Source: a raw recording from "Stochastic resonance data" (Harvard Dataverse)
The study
The authors patch-clamp isolated rabbit sinoatrial node (heart pacemaker) cells in perforated-patch current clamp, inject sine-wave or noise currents of different amplitudes, and image calcium, to examine the role of stochastic resonance (a possible effect of added noise on the response to weak signals).

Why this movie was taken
It is one of forty calcium recordings, not chosen for what it shows; some may be repeat trials on one cell. No current is applied for 0-10 s (frames 1-250, the movie's own baseline); white-noise current listed as 50 pA is injected through the pipette for 10-20 s (frames 251-500). No drug is listed; voltage is not shown. Top: calcium indicator fluorescence (dye not recorded), grey, fixed contrast. Bottom: same field as smoothed dF/F, black 0 to white 0.72, relative to each pixel's slowly varying 25th percentile; movement or focus shifts also show here. Frames are 40 ms, each averaging 16 camera frames (400 per second, inferred), binned 2x2. Pixel size is unknown. Other cells or debris may be in view; straight steps or a fine grid are probably camera artefacts. Brightness is not comparable between movies.

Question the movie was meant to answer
Does calcium activity in the cell differ between the baseline and the noise period, and if so when, where and how?

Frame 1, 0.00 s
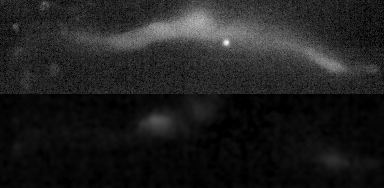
This is a single isolated rabbit pacemaker cell, a long thin spindle whose thickened middle probably holds the nucleus, loaded with an indicator that brightens when cytosolic calcium rises. In such cells, other work shows that the sarcoplasmic reticulum leaks calcium through ryanodine receptors in local releases. The sodium-calcium exchanger turns each release into a small inward current, which adds to the funny current and calcium currents to drive diastolic depolarization. When threshold is reached, L-type channels open and trigger release along the whole cell. SERCA and the exchanger then clear the calcium. The experiment will ask whether noise current through the pipette, starting at 10 s, changes this activity, for instance by pushing a subthreshold membrane over threshold.

At present, before any current, the cell is between whole-cell transients: most of its length sits near its own resting level in dF/F. Calcium is modestly raised in one patch beside the thick middle, more weakly in the bulge itself and near one tapering end. These separate patches fit local reticulum release without an action potential, though one frame cannot exclude the remnant of an earlier transient or a slight movement. Whether the cell is beating or dormant is still unknown.

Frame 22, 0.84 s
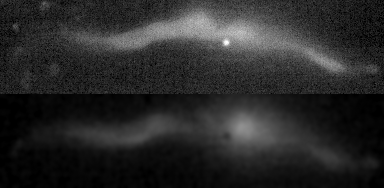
The cell is probably starting a spontaneous whole-cell calcium transient with no current applied, so it is unlikely to be dormant, though one event does not establish a rhythm. Until now it showed only local releases. The patch seen at the start faded within 0.16 s as a weak one appeared just beyond the bulge, and others flickered on the original side from 0.36 to 0.44 s. At 0.64 s a stronger release ignites at the bulge's edge and by 0.76 s activity has shifted out along that arm, like a short wave of ryanodine-receptor release.

From 0.76 s a second site, just beyond the bulge on the other side, builds over three frames and is the strongest point at 0.84 s. Calcium is by then weakly up along most of the cell, with the ends barely raised. This gradual build-up could be releases summing their exchanger current toward threshold, as described in other rabbit pacemaker cells (PMC3695077), or the foot of an action potential already opening L-type channels; without voltage these cannot be separated.

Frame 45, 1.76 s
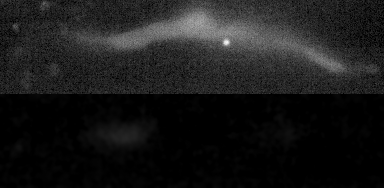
The cell completes its transient and returns to local, subthreshold release. Calcium jumps along the whole cell within about one frame and peaks near 0.92 to 0.96 s, including the fine tips, and the earlier unevenness largely disappears, supporting an action potential that recruits release everywhere. It has fallen to half by about 1.04 s and to a tenth by about 1.20 s, presumably through SERCA and sodium-calcium exchange. The bulge stays slightly raised longest, perhaps because nuclear calcium equilibrates slowly.

By 1.40 s ryanodine receptors release again just beyond the bulge, where calcium was strongest at 0.84 s, with a small companion at the bulge. This recurrence supports a local release behind that earlier hot spot. At 1.52 s a release ignites on the opposite arm near the bulge and travels outward along that arm, growing until 1.64 s, then fades by 1.76 s without invading the cell. It behaves like a short calcium wave that dies out, perhaps where receptors are still refractory. The reticulum has therefore refilled enough to release locally, but any resulting exchanger current has not visibly triggered another whole-cell transient.

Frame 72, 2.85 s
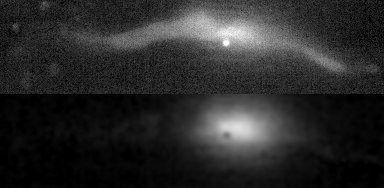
The cell fires a second spontaneous whole-cell transient, so it is active without injected current. It comes about 1.4 s after the first, but a single interval cannot show regularity. Calcium is at rest everywhere at 1.92 s. From 2.12 s the recurrent site just beyond the bulge releases, followed at 2.16 s by a spot on the opposite arm near the bulge, and calcium builds through 2.20 s before jumping from tip to tip by 2.28 s, again suggesting an action potential. Its rise displaces the bright particle slightly, perhaps a small twitch. Most of the calcium is cleared by 2.48 s.

A small release appears on the opposite arm at 2.65 s. From 2.81 s the recurrent site produces the strongest local release so far, and by 2.85 s it has spread around its origin while both ends stay near rest. That site rose less than its neighbours at 2.32 s, so its reticulum may have kept more calcium, though focus could contribute. Exchanger current from this release would depolarize the membrane, but no whole-cell response is visible yet.

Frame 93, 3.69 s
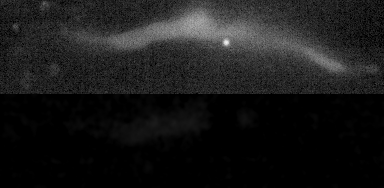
The large release at the recurrent site spreads through much of the cell without a clear beat. From its start at 2.81 s calcium moves outward along the particle-side arm, reaching the outer part near 2.93 to 2.97 s, while a separate focus ignites on the opposite arm at 2.89 s and drifts outward. The bulge lights last, near 3.01 s. Such staggered timing, unlike the two earlier transients, which rose along the cell within about one frame, fits a calcium wave passing between release sites better than an action potential. Both thin tips stay near rest and the cell-wide average reaches only about 40% of a beat. A weak electrical response hidden beneath it cannot be excluded without voltage. The spread shows that the stores were well filled soon after the second transient.

Calcium is largely cleared by 3.13 s and at rest by 3.29 s. The recurrent site releases again from 3.41 s. By 3.53 s the opposite arm releases strongly while the recurrent side rises diffusely, and by 3.61 s the opposite-arm release has extended to the bulge. Both have nearly faded by 3.69 s without a visible whole-cell response, so even strong, spreading local release does not always trigger one.

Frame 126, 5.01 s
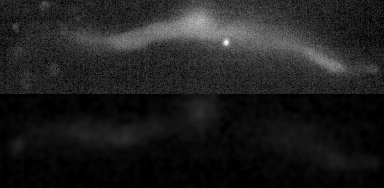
The cell fires its third spontaneous whole-cell transient, about 2.4 s after the second. Intervals of roughly 1.4 and 2.4 s make baseline firing irregular. Diastole again carries scattered local releases: a faint one at 3.93 s, weak ones on both arms at 4.05 s, a stronger patch just beyond the bulge beside the bright particle at 4.13 s, and two discrete spots on the other arm at 4.33 s. None of these visibly triggers a whole-cell response at once.

At 4.41 s a release at the bulge opens a slow climb. Calcium creeps up along the cell for about 0.2 s, with hot spots on both arms at 4.57 s, then jumps abruptly from tip to tip at 4.65 s and peaks near 4.69 s. The slow phase resembles the late diastolic calcium elevation that summed local releases produce in other rabbit pacemaker cells, where it accompanies faster depolarization (PMC3695077). The jump fits the action potential. Most calcium is cleared by 5.01 s, the opposite arm lagging on the way down, and the bulge again lingers slightly, consistent with slower nuclear equilibration.

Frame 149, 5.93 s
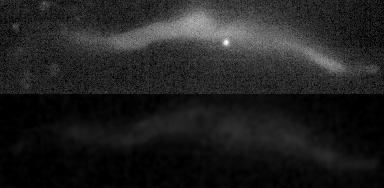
The cell spends this diastole in frequent local release, then raises calcium weakly along its whole length, possibly approaching a fourth transient. Calcium is near rest by 5.17 s, but from 5.25 to 5.33 s a broad release fills the region beside the bright particle, while a small spot appears on the other arm. By 5.45 s the broad release has faded to a weak rise farther down its arm, from spread or new release, as the bulge's edge and the adjoining other arm release more strongly. All are gone by 5.61 s, so even these neighbouring releases triggered no visible whole-cell response.

The base of the bulge then releases at 5.69 s, and two patches occupy the other arm and the bulge side at 5.77 s. From 5.81 to 5.93 s these blur into a slow rise that is low but nearly even from tip to tip. Late diastolic releases summing along the cell would give such a slow climb, as before the previous beat; the very foot of an action potential, with L-type entry beginning everywhere, is the alternative. Exchanger current from the releases may be carrying the membrane toward threshold.

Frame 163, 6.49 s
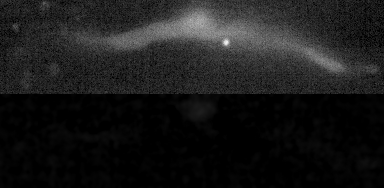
The weak cell-wide rise at 5.93 s led straight into the fourth spontaneous transient: calcium climbs steeply from 5.97 s and is high from tip to tip by 6.01 s, as expected if an action potential opens L-type channels and recruits reticulum release throughout. It follows the third by about 1.4 s, much like the first interval, still without injected current. It peaks near 6.05 s. Calcium remains high in both outer arms at 6.13 s but is already falling around the bulge and the particle, so clearance or the duration of release differs along the cell. The particle and one fine tip shift then, which fits a small twitch and makes local dF/F there unreliable.

Most calcium is gone by 6.29 s and the arms are near rest by 6.41 s, presumably through SERCA and the exchanger. Only the bulge stays faintly raised at 6.49 s, again consistent with slow nuclear equilibration. No clear local release has returned, perhaps because the stores are refilling and ryanodine receptors recovering.

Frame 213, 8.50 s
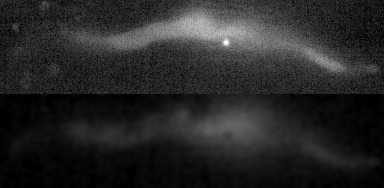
The cell goes through a long diastole full of local release, including one weak cell-wide rise that fails, and is only now approaching its fifth transient. From 6.85 to 7.01 s the base of the bulge and its neighbour release strongly; at 7.17 s the cell is almost at rest. At 7.29 s a spot fires on the opposite arm, by 7.37 s the recurrent site joins, and from 7.45 to 7.54 s calcium is weakly up from tip to tip. This rise reaches only about a tenth of a beat, the particle does not shift, and it fades by 7.62 s. It resembles the slow climbs before earlier beats, but without the jump. Summed local releases probably brought the membrane toward threshold without reaching it, although voltage is not shown.

The arm just beyond the particle releases at 7.82 s, and a stronger release at the bulge's edge moves onto the opposite arm between 7.98 and 8.14 s. After a brief rest, calcium rises again from 8.42 s and at 8.50 s is up toward both tips but highest at the recurrent site, resembling 0.84 s. More than 2.4 s has passed since the fourth beat, the longest gap so far.

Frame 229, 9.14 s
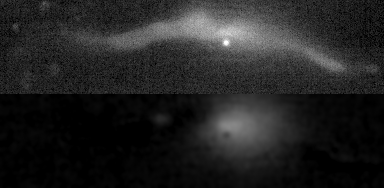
The cell completes its fifth spontaneous transient, then its recurrent site releases calcium strongly again. The weak rise at 8.50 s led into the upstroke: by 8.62 s calcium is high from tip to tip, as expected if an action potential recruits release throughout, and the particle shifts as in an earlier probable twitch. The beat comes about 2.6 s after the fourth. The recurrent site led at 8.50 s, but the opposite arm now rises most. By 8.70 s calcium is already falling around the particle while the outer arms stay high. Most is cleared by 8.82 s, with a faint remnant in the opposite arm until about 9.02 s.

A small release appears at the bulge's base at 9.02 s. By 9.14 s the recurrent site fires a large local release, with a faint spot on the opposite arm and both ends at rest. As at 2.85 s, this follows a transient in which the site rose less, so its store may have kept more calcium or recovered sooner, though out-of-focus light could mute its dF/F. No whole-cell response has followed yet.

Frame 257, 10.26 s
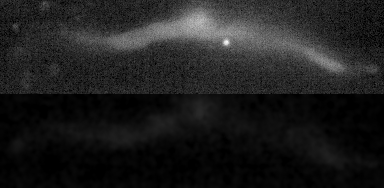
The cell enters the noise period at the top of its sixth spontaneous transient, which the injected current did not start: calcium peaks near 9.98 s, just before injection begins at 10 s, and is almost cleared by 10.26 s, as in earlier beats. Noise has had no discernible effect yet.

The large release at 9.14 s has vanished by 9.34 s without triggering the cell, again showing that one strong release may not reach threshold. A compact release follows at the bulge's edge, strongest at 9.54 s, and also dies. The cell is nearly quiet at 9.70 s, but at 9.82 s the opposite arm near the bulge and the recurrent site release together, and calcium builds through 9.86 s into the jump at 9.90 s. Every full transient so far has had such a build-up of local release in the preceding tenth of a second or so. At 9.90 s calcium in part of the bulge briefly lags behind both arms, then catches up.

Baseline therefore holds six whole-cell transients in 10 s, at intervals of roughly 1.4 to 2.6 s, with local release common between them.

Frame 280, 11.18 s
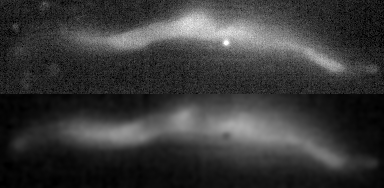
The cell fires two whole-cell transients in quick succession, its seventh and eighth and the first to begin under noise current. Calcium is near rest at 10.42 s, jumps from tip to tip by 10.58 s, is almost cleared by 10.86 s, and rises again along the whole cell at 11.18 s. The quiet part of the bulge at 11.18 s resembles the lag at 9.90 s, so this is probably an upstroke.

Both intervals are roughly 0.6 s, less than half of any baseline interval, so noise is probably carrying the membrane to threshold earlier. Local release still takes part. A compact release on the opposite arm near the bulge appears at 10.50 s, one frame before the first upstroke, and a stronger one there with a weak companion at the base of the bulge precedes the second from 11.06 to 11.14 s. Their exchanger current may have helped, although before the first beat the cell-wide build-up is much shorter than at baseline. The strong seventh transient shows that the reticulum still had ample calcium to release after the short pause.

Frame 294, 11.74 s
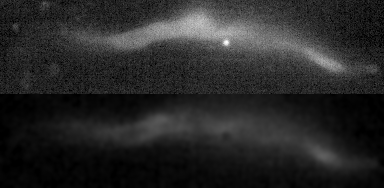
The cell completes its eighth transient and is probably already starting a ninth. The rise at 11.18 s was indeed an upstroke: calcium peaks at 11.22 to 11.26 s along the whole cell, the bulge catching up, and the particle shifts slightly in another probable twitch. The outer particle-side arm rises clearly less than in the beat before. Most is cleared by 11.38 s, the opposite arm last, and the cell is near rest by 11.54 s.

At 11.66 s ryanodine receptors release locally between the bulge and the particle. Only 0.08 s later calcium is weakly raised along nearly the whole cell, too fast for a wave from that patch, so an action potential is likely beginning. Added hot spots near the bulge on the opposite arm and far out on the particle's arm suggest local releases joining in.

This would be a third consecutive interval of about 0.6 s, against a baseline minimum near 1.4 s, making chance clustering less likely and favouring faster firing under noise. Exchanger current from the 11.66 s release may have helped, so noise need not be the immediate trigger of this beat.

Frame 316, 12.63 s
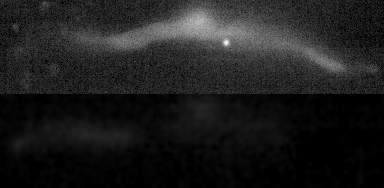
The cell completes its ninth transient and fires a tenth only about 0.5 s later, far shorter than any baseline interval. The weak rise at 11.74 s was an upstroke: calcium peaks from tip to tip near 11.82 s, with the largest probable twitch so far, and is almost at rest by 12.18 s. Only faint spots are visible at 12.26 s, yet by 12.34 s the whole cell is bright again. That favours injected noise carrying the membrane to threshold with little help from exchanger current, although weak or out-of-focus release could be missed.

The two beats recruit different regions. The outer particle-side arm, which had the early hot spot, rises strongly in the ninth but less than half as much in the tenth, whereas the outer opposite arm does the reverse. The middle of the cell changes less. Regions that released heavily probably had too little time to refill or recover; movement may contribute. By 12.63 s only the opposite arm and bulge retain a faint rise. Four transients in about 2.6 s of noise is roughly two and a half times the baseline rate of six in 10 s.

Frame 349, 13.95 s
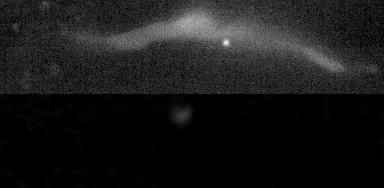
The cell fires an eleventh transient, then pauses in local release even though noise continues. The tenth has largely cleared by 12.67 s, and a weak release appears between the bulge and the particle at 12.83 s. Two faint spots at 12.99 s are all that precedes the next jump, and by 13.07 s calcium is high from tip to tip, roughly 0.7 s after the tenth. The outer particle-side arm, weak in the tenth, is bright again and the outer opposite arm is weaker, supporting the idea that reticulum or ryanodine receptors there alternate between releasing and recovering.

Most calcium is cleared by 13.31 s and the cell is at rest by 13.51 s. At 13.71 s separate releases flank the bulge, one on the opposite arm and one toward the particle. Both fade, leaving only a compact release at the bulge's edge at 13.95 s, with no visible cell-wide response.

This gap already approaches 0.9 s, so noise does not impose a fixed short interval. Its fluctuations may now be unfavourable, or the membrane less excitable. Five transients in about 4 s is still about twice the baseline rate.

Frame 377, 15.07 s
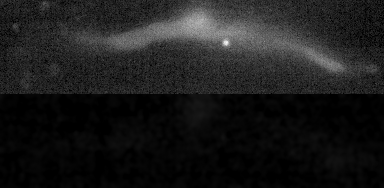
The cell fires its twelfth and thirteenth transients, ending the pause and then shortening the interval again. Calcium jumps from 13.99 s and peaks near 14.07 s, about 1 s after the eleventh, with another probable twitch. The compact release at 13.95 s may have helped through exchanger current, though earlier ones of this kind often failed to trigger a beat.

Calcium is nearly cleared by 14.31 s and at rest everywhere from 14.51 s, yet at 14.67 s it is up along the whole cell and by 14.75 s it peaks, about 0.7 s after the previous beat. No local release is visible in the preceding tenth of a second, favouring direct depolarization by noise, although a release too weak or too far out of focus could be missed. The outer opposite arm rises about 40% less than in the twelfth and does not linger as usual at 14.87 s, consistent with incomplete refilling or receptor recovery there.

By 15.07 s only the bulge is faintly raised. Seven transients in 5 s of noise, against six in 10 s of baseline, is more than double, with intervals still variable.

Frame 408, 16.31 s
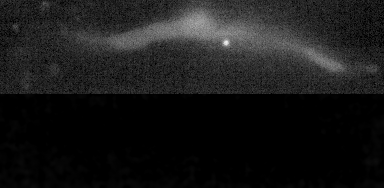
The cell fires its fourteenth transient about 0.85 s after the thirteenth, then makes a weaker cell-wide calcium response unusually soon. It is at rest from 15.27 s and almost silent at 15.47 s, yet calcium is up from tip to tip at 15.51 s and peaks near 15.59 s, again with no local build-up of the kind seen at baseline. The outer opposite arm, weak in the thirteenth, is strong again, fitting recovery of its reticulum during the longer pause.

Most calcium is cleared by 15.91 s, yet at 15.95 s it rises again along the whole cell and peaks at 15.99 s, about 0.4 s after the previous peak, at a little under half its size. It is most in the inner opposite arm and adjoining bulge, is fading by 16.11 s and has cleared by 16.31 s. The near-simultaneous rise, including the outer arms, fits a second electrical response rather than a wave. Noise probably re-excited the membrane while L-type channels and ryanodine receptors were still recovering, with local release adding near the bulge.

Eight clear transients in 6.3 s of noise, plus this smaller one, already exceed the whole baseline count of six.

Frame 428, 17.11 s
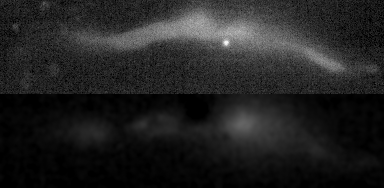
The cell spends this pause in local release despite continuing noise, then probably begins another whole-cell transient. Faint spots near the particle at 16.43 s become a broad weak release at the recurrent site at 16.47 s. By 16.59 s two strong, separate releases occupy the opposite arm, one farther out and one at the bulge's edge. By 16.71 s both have faded and the stretch between them is raised, perhaps because short waves from each ran together and died as they met refractory receptors; a separate release there is equally possible. Neither this nor the weak diffuse rise on the particle side at 16.83 s visibly triggers a beat, and the cell is at rest by 16.99 s.

At 17.11 s calcium is weakly up in both arms, strongest at the recurrent site, while the bulge stays dark as in earlier upstrokes. That is about 1.5 s after the fourteenth transient, or 1.1 s after the smaller response. Under noise, then, a baseline-length pause and strong local releases can still occur, perhaps because a longer pause lets stores refill.

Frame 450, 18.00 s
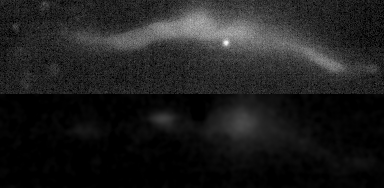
The cell completes its fifteenth transient, so the weak rise at 17.11 s led into an upstroke. Calcium peaks near 17.23 s from tip to tip, the bulge has caught up and the particle shifts in another probable twitch. Both outer arms respond strongly, as expected if the pause of about 1.6 s after the fourteenth beat let reticulum and ryanodine receptors recover throughout. By 17.39 s calcium has fallen most around the particle and lingers in the arms, and by 17.56 s it is almost cleared.

After faint activity at the recurrent site at 17.72 s, the cell is close to rest by 17.84 s. At 18.00 s that site releases broadly while a compact source fires on the opposite arm near the bulge. With the bulge dark and the far opposite arm faintly raised, this resembles 17.11 s and could be another upstroke, or only paired local releases.

Nine clear transients plus one smaller in 8 s is still nearly twice the baseline rate, although firing has been slower since 16 s than at the start of noise.

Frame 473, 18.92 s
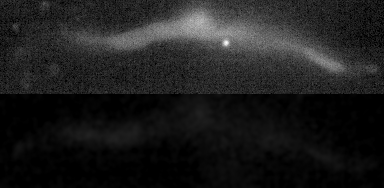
The cell fires its sixteenth and seventeenth transients about 0.55 s apart, returning to the short intervals seen earlier under noise. The 18.00 s activity led directly into a beat: calcium is high along most of the cell by 18.08 s, so the paired sources were either late-diastolic releases or part of its upstroke. Most is cleared by 18.32 s. At 18.44 s only a faint release remains on the opposite arm near the bulge, and at 18.56 s the cell is blank, yet it is up along its whole length at 18.60 s. This again favours noise-driven depolarization with little visible help from local release.

The outer opposite arm and both thin tips rise weakly in the first beat and more in the second, the outer arm by more than half again, while the bulge and inner opposite arm hardly change. Differences in store filling and receptor recovery could explain this, though movement may contribute. By 18.92 s calcium is nearly cleared.

Eleven clear transients plus one smaller in 8.9 s is about twice the baseline rate.

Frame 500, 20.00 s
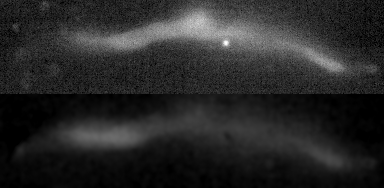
The cell ends the noise period with its eighteenth and nineteenth transients, at intervals of roughly 0.7 and 0.5 s. Small releases near the bulge on the opposite arm at 19.04 to 19.12 s fade before the first, which is bright from tip to tip at 19.28 s. The cell is blank at 19.72 and 19.76 s, yet raised along its whole length at 19.80 s and peaking at 19.84 s, again favouring noise-driven depolarization.

The outer opposite arm rises half as much in the eighteenth beat as in the nineteenth, where it also lingers, while the bulge region changes only slightly the other way. With the previous pair this makes four alternating beats, and the same arm also alternated from the seventh through the fourteenth, resembling local calcium alternans from incomplete store or receptor recovery.

Noise therefore brought thirteen clear transients plus one smaller in 10 s, against six at baseline: about twice as frequent, still irregular, and usually starting abruptly without the local build-up that preceded every baseline beat. A single trial without voltage or a recovery period cannot establish stochastic resonance.

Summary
This isolated rabbit pacemaker cell couples local sarcoplasmic reticulum calcium release to membrane excitation. In other work, ryanodine-receptor releases drive inward sodium-calcium exchange current; at threshold, L-type channels open and recruit release throughout the cell, then SERCA and the exchanger clear the calcium.

At baseline the cell beat spontaneously but slowly, with six whole-cell transients (peaks near 0.92, 2.32, 4.69, 6.05, 8.62 and 9.98 s) at irregular intervals of about 1.4-2.6 s. Local releases filled the diastoles, particularly beside the bulge. One spread through much of the cell as a staggered wave without a clear beat (2.81-3.05 s), and a weak cell-wide rise failed at 7.45 s. The sixth transient peaked just before injection.

Under noise the cell produced thirteen clear transients plus a smaller, near-simultaneous one at 15.99 s. Intervals between clear beats ran from about 0.5 to 1.6 s, averaging 0.76 s against 1.8 s at baseline. One longer pause with strong local release persisted (16.43-16.83 s). Calcium still cleared to near rest between most beats, and the movie ends with the last transient partly decayed at 20.00 s.

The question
Calcium activity does differ. Whole-cell transients rose from six to thirteen or fourteen per 10 s, starting within the first second of noise (10.62 and 11.22 s). Each clear beat still rose along the cell almost at once, though the average peak was somewhat smaller.

How beats began also changed. Every baseline beat followed a build-up of local release lasting about 0.1-0.25 s, like the late diastolic calcium elevation described in other rabbit pacemaker cells (PMC3695077). Under noise twelve of thirteen beats lacked it 0.08 s before the jump; 11.22 s was the exception. Local releases were also scarcer at the same delay after a beat, 0.45-0.9 s: clear in about half of baseline frames and one in seven noise frames. This favours noise depolarizing the membrane directly, before the stores have refilled enough to release. Pauses at 13.51-13.95 and 16.31-17.07 s show that noise did not impose a rhythm.

With one trial, no voltage and no recovery period, neither causation nor stochastic resonance is established. In two other recordings at the same listed current, counts went from 9 to 12 and from 18 to 14, so faster firing is not a general outcome.

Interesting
First, the outer opposite arm alternated strong and weak responses from 11.22 to 15.59 s (seven beats) and again from 18.08 to 19.84 s. The outer particle-side arm alternated in the opposite sense from 11.22 to 13.07 s. This could be local calcium alternans from incomplete store refilling or receptor recovery; out-of-phase regions are known in rabbit atrial cells (PMC9855423). Confidence is moderate, given possible movement and uneven intervals. Paced short intervals and a store-calcium indicator would test it.

Second, the site beside the bulge released repeatedly, most strongly after it had risen less than its neighbours in the preceding beat (2.85 and 9.14 s). It may keep more calcium or hold more excitable receptor clusters. Recurrence is fairly certain, the cause is not. Confocal imaging, caffeine and ryanodine-receptor staining would help.

Third, the bulge kept a faint signal after the rest of the cell had cleared, typically by nearly 0.1 s late in the decay (5.01, 6.49 and 15.07 s), while its half-rise was hardly delayed. Slow nuclear decay, known in other heart cells (PMC10705675), could explain this. Confidence is moderate, because thickness and focus could contribute; a nuclear stain with confocal line scans would decide.

